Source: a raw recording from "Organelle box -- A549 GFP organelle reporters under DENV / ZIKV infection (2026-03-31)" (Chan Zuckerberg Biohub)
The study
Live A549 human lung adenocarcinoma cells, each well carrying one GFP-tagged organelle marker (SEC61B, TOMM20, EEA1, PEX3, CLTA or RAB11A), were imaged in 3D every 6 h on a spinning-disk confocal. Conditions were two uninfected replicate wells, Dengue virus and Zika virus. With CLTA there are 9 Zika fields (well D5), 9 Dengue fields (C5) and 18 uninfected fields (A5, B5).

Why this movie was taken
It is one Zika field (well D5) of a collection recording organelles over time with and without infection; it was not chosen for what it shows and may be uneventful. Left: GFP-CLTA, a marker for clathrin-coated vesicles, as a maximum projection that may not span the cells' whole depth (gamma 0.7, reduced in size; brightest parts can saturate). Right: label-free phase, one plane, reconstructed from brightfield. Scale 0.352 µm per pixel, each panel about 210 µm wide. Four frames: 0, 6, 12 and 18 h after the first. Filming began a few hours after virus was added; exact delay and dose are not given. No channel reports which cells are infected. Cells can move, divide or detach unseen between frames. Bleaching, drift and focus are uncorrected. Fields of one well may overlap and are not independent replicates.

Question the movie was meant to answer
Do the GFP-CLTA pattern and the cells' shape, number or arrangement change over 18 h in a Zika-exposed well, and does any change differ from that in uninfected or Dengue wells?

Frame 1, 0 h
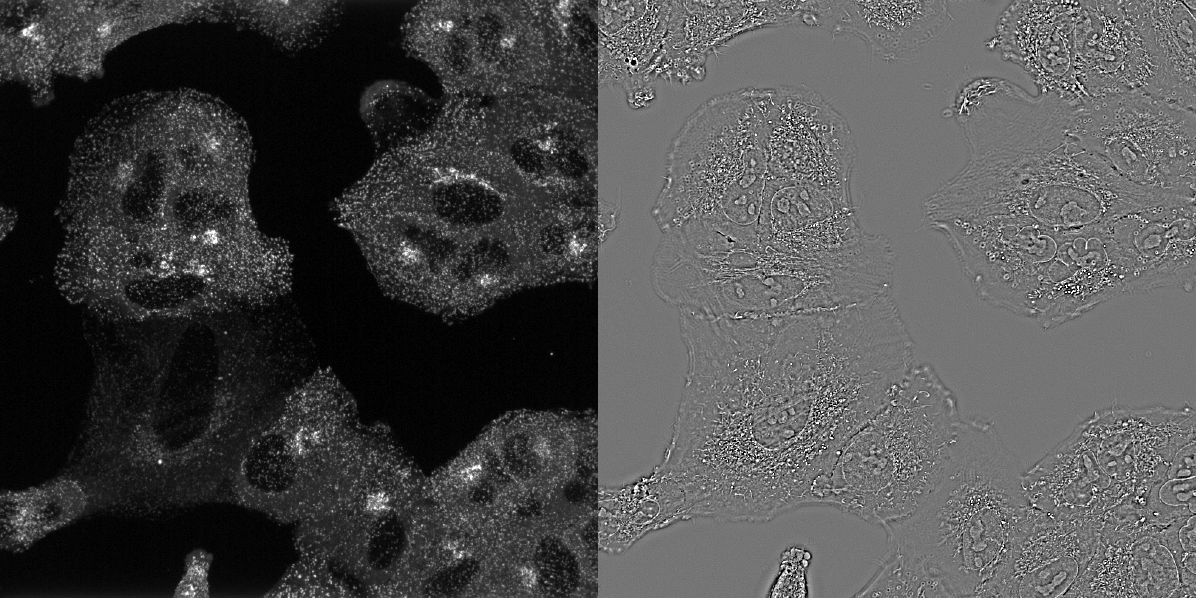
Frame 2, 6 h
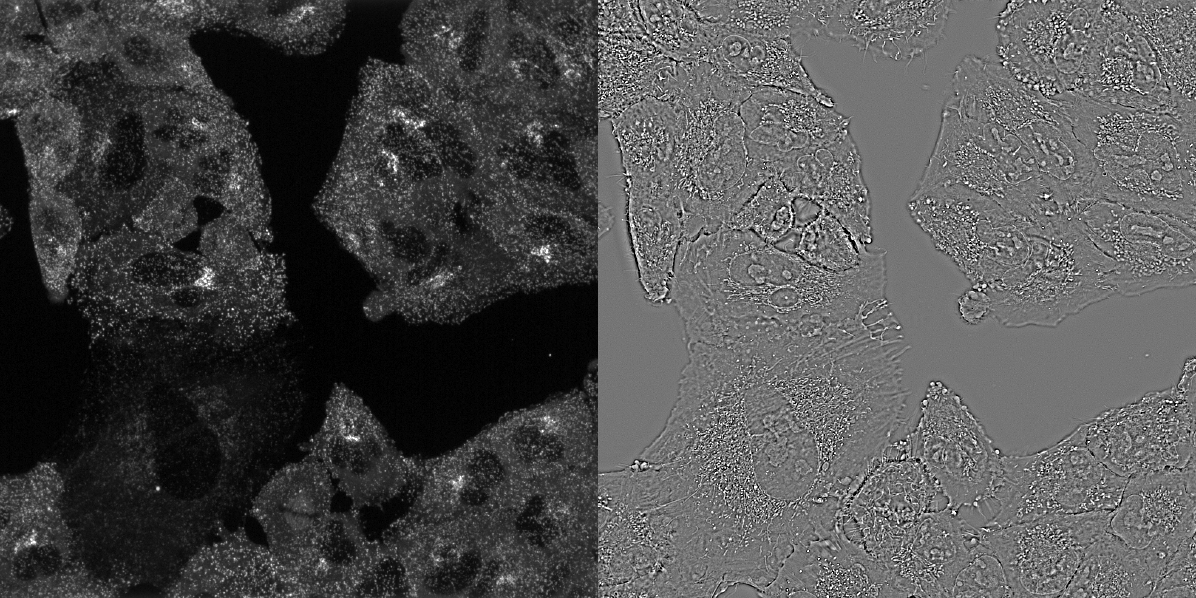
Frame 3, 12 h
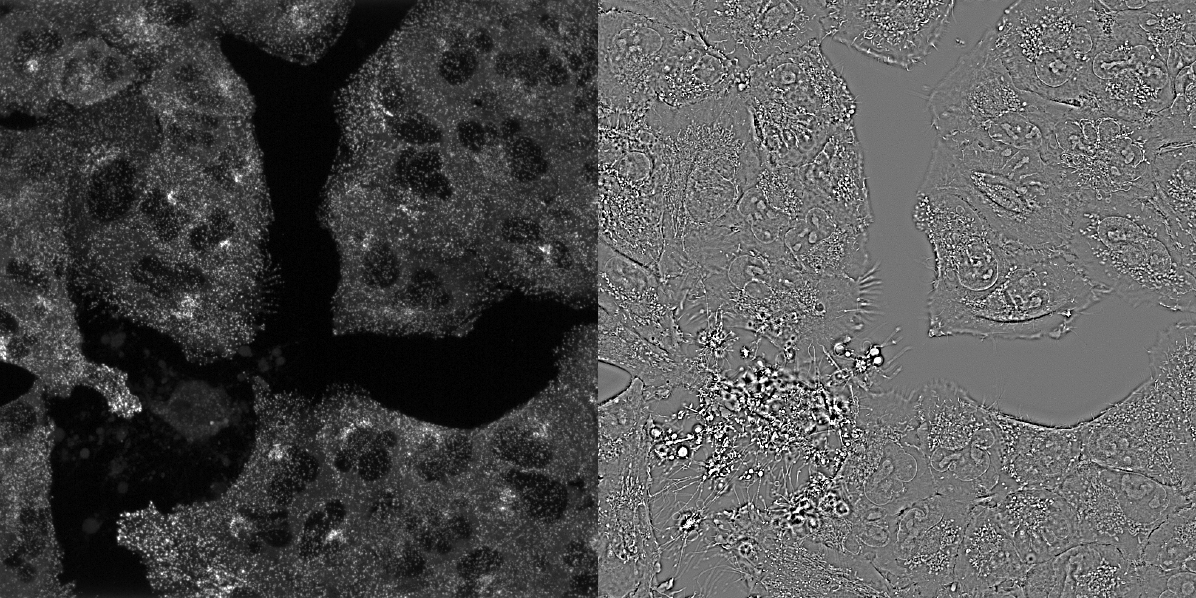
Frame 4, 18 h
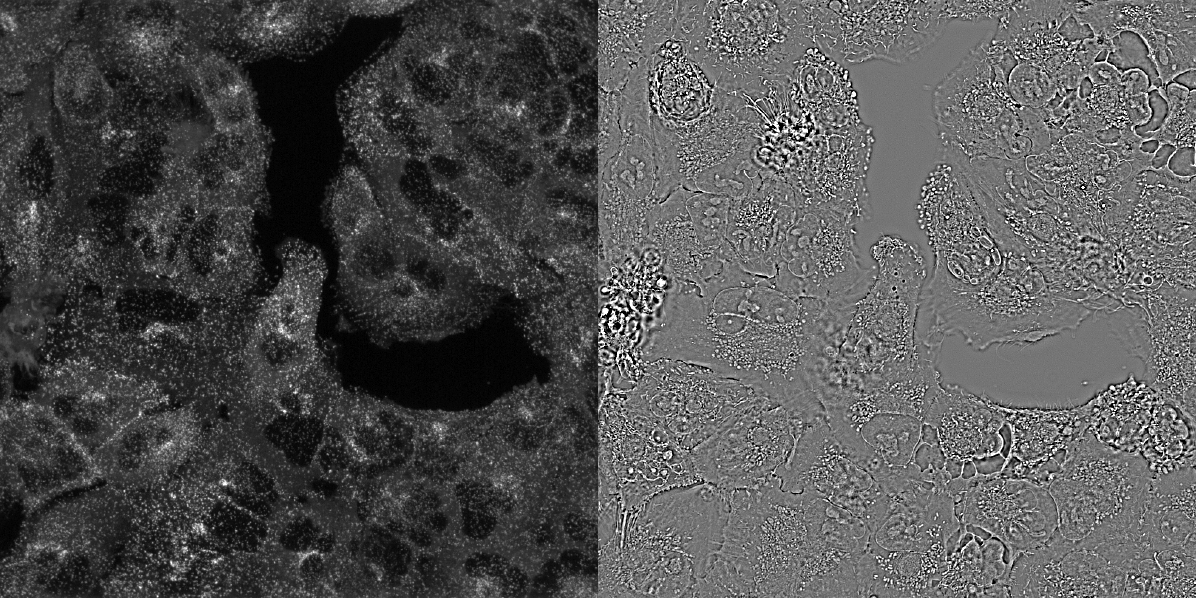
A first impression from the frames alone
CLTA-dense, blunt protrusions point into the dead cell's space. Two neighbours carry large, crowded GFP-CLTA puncta at protrusion tips, about 1.5 and 2.3 times the typical cell signal, while other free margins bordering the channel are less dense. This may mark a local rise in coats or flat plaques in cells crawling over substrate that the dead cell had occupied, or cells preparing to take up debris. Thicker tips in a projection could produce the same brightness, although the enlarged individual puncta suggest more than diffuse thickness.

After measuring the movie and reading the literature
Extra-bright clathrin spots on two protrusions beside corpse
In one field at one time point, two protrusions reaching into the gap left by a dead cell carried clathrin spots roughly three times brighter than usual, but three other margins beside the same dead cell and four beside another did not, so a link to cell death is not shown.

What cannot be tested comes first. Whether these are larger coats, flat plaques or well-focused membrane needs z-slices and AP2 or integrin beta5 labels; whether the tips advance or retract needs frames minutes apart. Neither exists here. The corpse test that could be run came out mainly against the proposal.

Between 6 and 12 h a large, flat, dim GFP-CLTA cell broke up, leaving debris and many thin fibres on its ground. At 12 h two neighbours reach into the gap with blunt protrusions carrying conspicuous clathrin spots. Median spot amplitude is 272 and 204, against 67-90 for free margins in all 24 frames of six movies. In an edge scan, 4 of the 7 highest sites lie on these two protrusions; the scan also finds perinuclear clusters visible by eye, so it detects bright structures.

Several measurements limit this. Spot density is ordinary at both tips, though high just behind the lower one. Width differences are below a pixel. Diffuse signal is ordinary in the boxes but at the 83rd percentile in the upper-tip disc, so thickness may contribute. Mean brightness is matched or exceeded at margins without a corpse, including an uninfected edge at 271, though with dimmer spots and perhaps perinuclear signal included. A maximum projection can merge or favour in-focus membrane, and could produce part of the effect. The boxes were chosen after seeing the tips.

The corpse link is weak. Of five measured margins around this corpse, two are bright; the other three have medians of 63-74, although one spot-poor site among them passes a looser scan. Around a second corpse, in Zika field 5 at 18 h, none of four rims is bright. The lower cell is bright well behind its tip, and its area was mildly raised at 6 h, before death. At 18 h the gap is closed and this state is not seen.

My best reading, inferred, is local or cell-specific brightening of clathrin coats in two protrusions moving in a fresh gap. Uptake of debris is not favoured, because no cup or ring is seen around a fragment, although clathrin does label corpse phagosomes in C. elegans (PMC3656144). The nearest work I opened reports that flat lattices vanish at a migrating wound front (PMC10225744), the opposite direction. What remains as new is a single sighting. The record has no paper and no result on this. With infected cells unmarked and one positive corpse, nothing about Zika follows.

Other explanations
(1) Focus, folding or projection geometry, about 20%. A maximum projection does not add thickness, but it can merge spots from upper and lower membrane or favour membrane in focus. For: diffuse level is somewhat high in the upper-tip disc; width differences are sub-pixel. Against: spot amplitude rises 2.5-3.5x while diffuse level in the boxes is ordinary. Z-slices needed, not available.
(2) Response to ground or fibres left by the dead cell, about 20%. For: fibres and debris surround both tips; clustering in one gap. Against: 3 of 5 margins here and 4 of 4 at the other corpse lack it; flat lattices are reported lost at a migrating wound front (PMC10225744).
(3) Clathrin gathering to take up debris, about 8%. For: debris adjoins the tips; clathrin labels corpse phagosomes in C. elegans (PMC3656144). Against: no ring or cup seen around a fragment; bright spots fill the protrusion.
(4) A Golgi/TGN cluster, about 2%: no nucleus in either tip, and spots reach the edge.
A Zika effect is untested: infected cells are unmarked and only one corpse shows this.

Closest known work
Nearest: PMC10225744 (opened). Flat clathrin lattices vary with matrix and are lost from the migrating front within 80 min of wounding. Same: large clathrin structures at margins beside a gap. Differs: loss rather than gain, TIRF, AP2 and integrin beta5 markers, no corpse.
PMC10920918 (opened): clathrin plaques, adhesion networks and retraction fibres interconvert; clathrin reported to leave plaques anchoring mitotic retraction fibres. Differs: no dead cell. 
PMC3656144 (opened): clathrin and AP2 are needed for engulfment and appear on corpse phagosomes in C. elegans. Differs: no phagosome seen here.
Abstracts only: PMC6148028 and PMC5511353 (plaques, rigidity, adhesion), PMC11390485 (corpse clearance by epithelial cells).
Left as new: only the sight of two protrusions with bright clathrin spots beside one corpse; no mechanism.

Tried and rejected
Saturation: few pixels. Thickness alone: not favoured, though the upper-tip disc has a raised diffuse level. Crowding: not established. General corpse response: 3 of 5 and 4 of 4 margins lack it. Whole-cell scan: 235 sites, mostly TGN-like clusters in the 24 viewed, uninformative alone; limited to edges it recovered both protrusions. Low-solidity 'protrusions': only 12 sites, too few. Earlier wording '5 of the top 11' depended on the order of tied sites and is withdrawn for 4 of 7. Two further movie folders were on disk without my opening them; left unread.

